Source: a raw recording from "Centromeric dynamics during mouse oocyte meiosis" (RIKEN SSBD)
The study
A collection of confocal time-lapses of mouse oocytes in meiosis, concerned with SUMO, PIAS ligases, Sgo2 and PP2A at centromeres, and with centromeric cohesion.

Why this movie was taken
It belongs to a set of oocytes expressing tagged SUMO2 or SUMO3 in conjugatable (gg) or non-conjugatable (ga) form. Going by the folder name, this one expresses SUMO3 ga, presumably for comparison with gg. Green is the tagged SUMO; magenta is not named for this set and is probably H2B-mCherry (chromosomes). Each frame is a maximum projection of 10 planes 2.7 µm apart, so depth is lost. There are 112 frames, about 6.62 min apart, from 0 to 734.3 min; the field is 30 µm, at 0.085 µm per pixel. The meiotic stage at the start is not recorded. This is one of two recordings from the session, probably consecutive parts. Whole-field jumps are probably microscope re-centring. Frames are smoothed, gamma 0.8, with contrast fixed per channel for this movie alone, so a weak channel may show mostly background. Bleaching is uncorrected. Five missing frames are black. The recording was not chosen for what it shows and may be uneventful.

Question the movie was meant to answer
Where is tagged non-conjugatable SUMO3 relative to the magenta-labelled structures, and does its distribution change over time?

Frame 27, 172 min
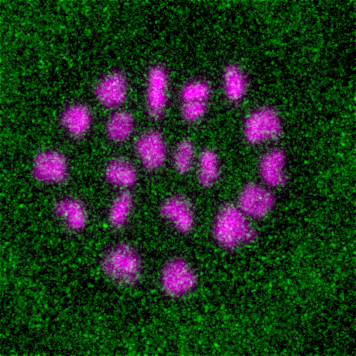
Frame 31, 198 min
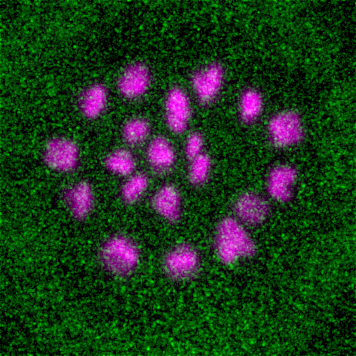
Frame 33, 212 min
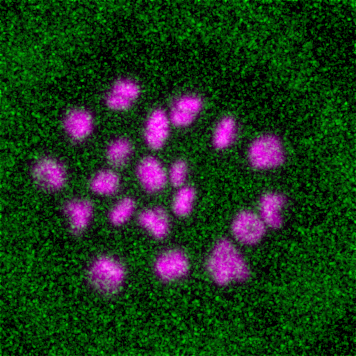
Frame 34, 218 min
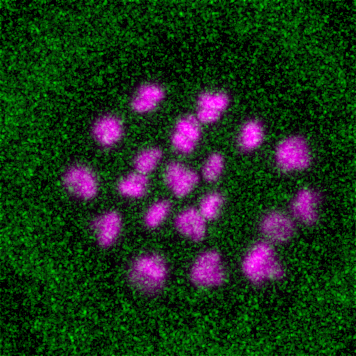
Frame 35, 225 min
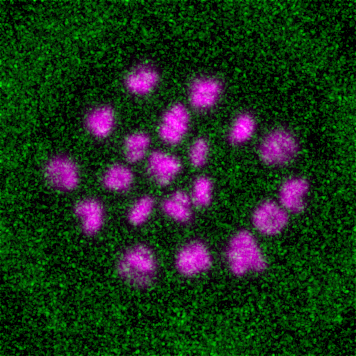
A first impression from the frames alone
Two small bivalents stay neighbours for over 2.5 h while one circles about half a turn around the other. On the contact sheets these two bodies stay about 2-3.3 µm apart from 172 to 331 min, while other inner contacts form and break. The line from the smallest body to its partner points right and slightly down at 172 min, down at 212-271 min, down-left at 291-311 min and left at 331 min. That is roughly 150 degrees of mostly one-way rotation. The array does not turn with them: its upper rim stays on top, and the only shared turn noted was about 4 degrees the other way. A lasting neighbour pair that revolves could reflect a link between non-homologous bivalents (for example through pericentromeric heterochromatin), a shared or twisting microtubule bundle, or slow local swirl in the spindle. It could also be chance neighbour exchange. The notes recorded only their distance changes. Distances and angles are my estimates from sampled frames.

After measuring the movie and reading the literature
Two small chromosome pairs orbit, probably by jostling
In one maturing mouse egg, 1 of 190 possible couples of paired chromosomes stayed within 4 micrometres for over 2.5 hours while one partner moved almost half a turn around the other; crowded jostling is the likeliest cause, but the movie cannot rule out a link.

The tests that would settle a link, namely z-stacks and labels for satellite DNA, centromeres and microtubules, could not be run. What follows concerns motion only, in 1 pair of 1 oocyte.

During meiosis I this oocyte's 20 bivalents form a ring, fill its centre and contract into a plate seen nearly end-on. Two small inner bivalents stay together while one travels around the other. The event is real: tracking every body shows no identity swap. From 172 to 331 min they stay 2.40 ± 0.36 µm apart and their joining line turns 156°. The array turns 21° in the same sense, so 135° belongs to the pair. The partner is about the fourth smallest body, not the second.

The closeness is unusual: 1 of 190 pairs stayed within 4 µm, and mutual nearest-neighbour persistence was 88% against 58% for the next pair. From other close episodes, lasting this long has a chance of about 0.10. The turn is also uncommon under random slip: P is 0.013-0.029 for this pair and 0.03-0.08 for any of 35 near pairs. Its drift is significant (t = 3.0) and its distance returns to the mean more strongly than in all but one of the 35. These results speak against pure chance, though the pair was picked because it looked striking.

Other results favour ordinary motion. Its per-step turning matches that of other pairs at under 3 µm, 11.0° against 10.4°. Three of 35 near pairs slipped farther sideways and were more extreme for their own spacing; one adjacent pair turned 119° the opposite way. The two lay 7.1 µm apart at 99 min, move together no more than each does with a shared third neighbour, and show no bridge at anaphase.

Projection could contribute: depth is lost, so true distances may be larger and the path may not be planar. It is unlikely to create the turn, since the bodies never overlap and the plate is nearly end-on. Smoothing does not move centroids enough to matter, and one black frame in the window leaves no ambiguous gap.

The nearest paper opened, PMC11423871, gives a preferred spacing of 2.4 µm in mouse MII plates from repulsion between chromosomes; the remaining new part is a single MI pair turning at that spacing. I judge ordinary crowded rearrangement about 75% likely and some coupling about 15-18%. No other movie opened offered an adequate test (0 of 4).

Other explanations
1. Chromatin link between non-homologous bivalents, about 0.09. For: tightest pair, long persistence, stronger-than-usual return to its mean distance. Against: apart at 99-140 min, no co-movement beyond that shared with neighbour 4, no visible bridge. Needs satellite/centromere or DNA-thread labelling: not available.

2. Shared or twisting microtubule bundle, about 0.09. For: net one-way drift (t = 3.0), restoring behaviour. Against: two bouts, no step persistence, and nearby pair 2-8 turned the opposite way. Needs a spindle marker: not available.

3. Coherent local swirl or whole-array rotation, about 0.05. The array accounts for 21° only. A local affine flow from the other 18 bodies predicts about -6° against +143° observed, but this sparse fit also fails for 2-8 and 0-1, so a very local swirl is not excluded.

4. Identity swap, splice or projection artefact, about 0.02. Every intermediate frame was inspected; frame 36 is the only black one in the window. See full report for projection.

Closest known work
Nearest opened: PMC11423871 (passages): in mouse MII oocyte plates chromosomes are locally ordered with a preferred separation of 2.4 ± 0.1 µm, attributed to long-range repulsion through the microtubule network. Same: lateral spacing in a mouse oocyte plate, a value matching this pair's 2.40 µm mean (suggestive only; these are MI bivalents). Left as new: one MI pair keeping that spacing while turning 135°; the passages read report no pair orbit.

PMC4507009 (passages): all kinetochores tracked in 3D through mouse MI. Same: whole-complement tracking in MI. Differs: passages read concern bivalent separation, not neighbours turning.

PMC2615114 (passages): heterochromatic threads in Drosophila prometaphase I oocytes, mainly between achiasmate homologs, possible X-4 threads. Same: type of link proposed. Differs: species, threads seen directly.

PMC8699862 (passages): non-homologous pericentromeric associations in mouse spermatocyte prophase I. Differs: sex and stage; X-autosome associations suggested to be correctable before metaphase I.

PMC6523234 and PMC6063951 (abstracts only): twist and rotational forces in mitotic spindles; rotation of single bivalents in mouse MI, not one around another.

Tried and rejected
Whole-array rotation (21°, or 20° from the outer ring) and local affine flow do not explain the turn. Association since early prometaphase was rejected: 7.1 µm apart at 99 min. The tracker does see pairs part: 0-1 opened from 3.3 to 6.4 µm. My first claim that such a turn is expected about once among 35 pairs was tested at each pair's own spacing and rejected. In SUMO2ga L4 the fit mixes body 20 with body 3 in late frames and bodies 4, 8, 16, 20 overlap in frame 23, so only the rough rotation range was used. Post hoc choice of the most striking pair makes every P value here optimistic; bootstrap also treats overlapping pairs as independent.

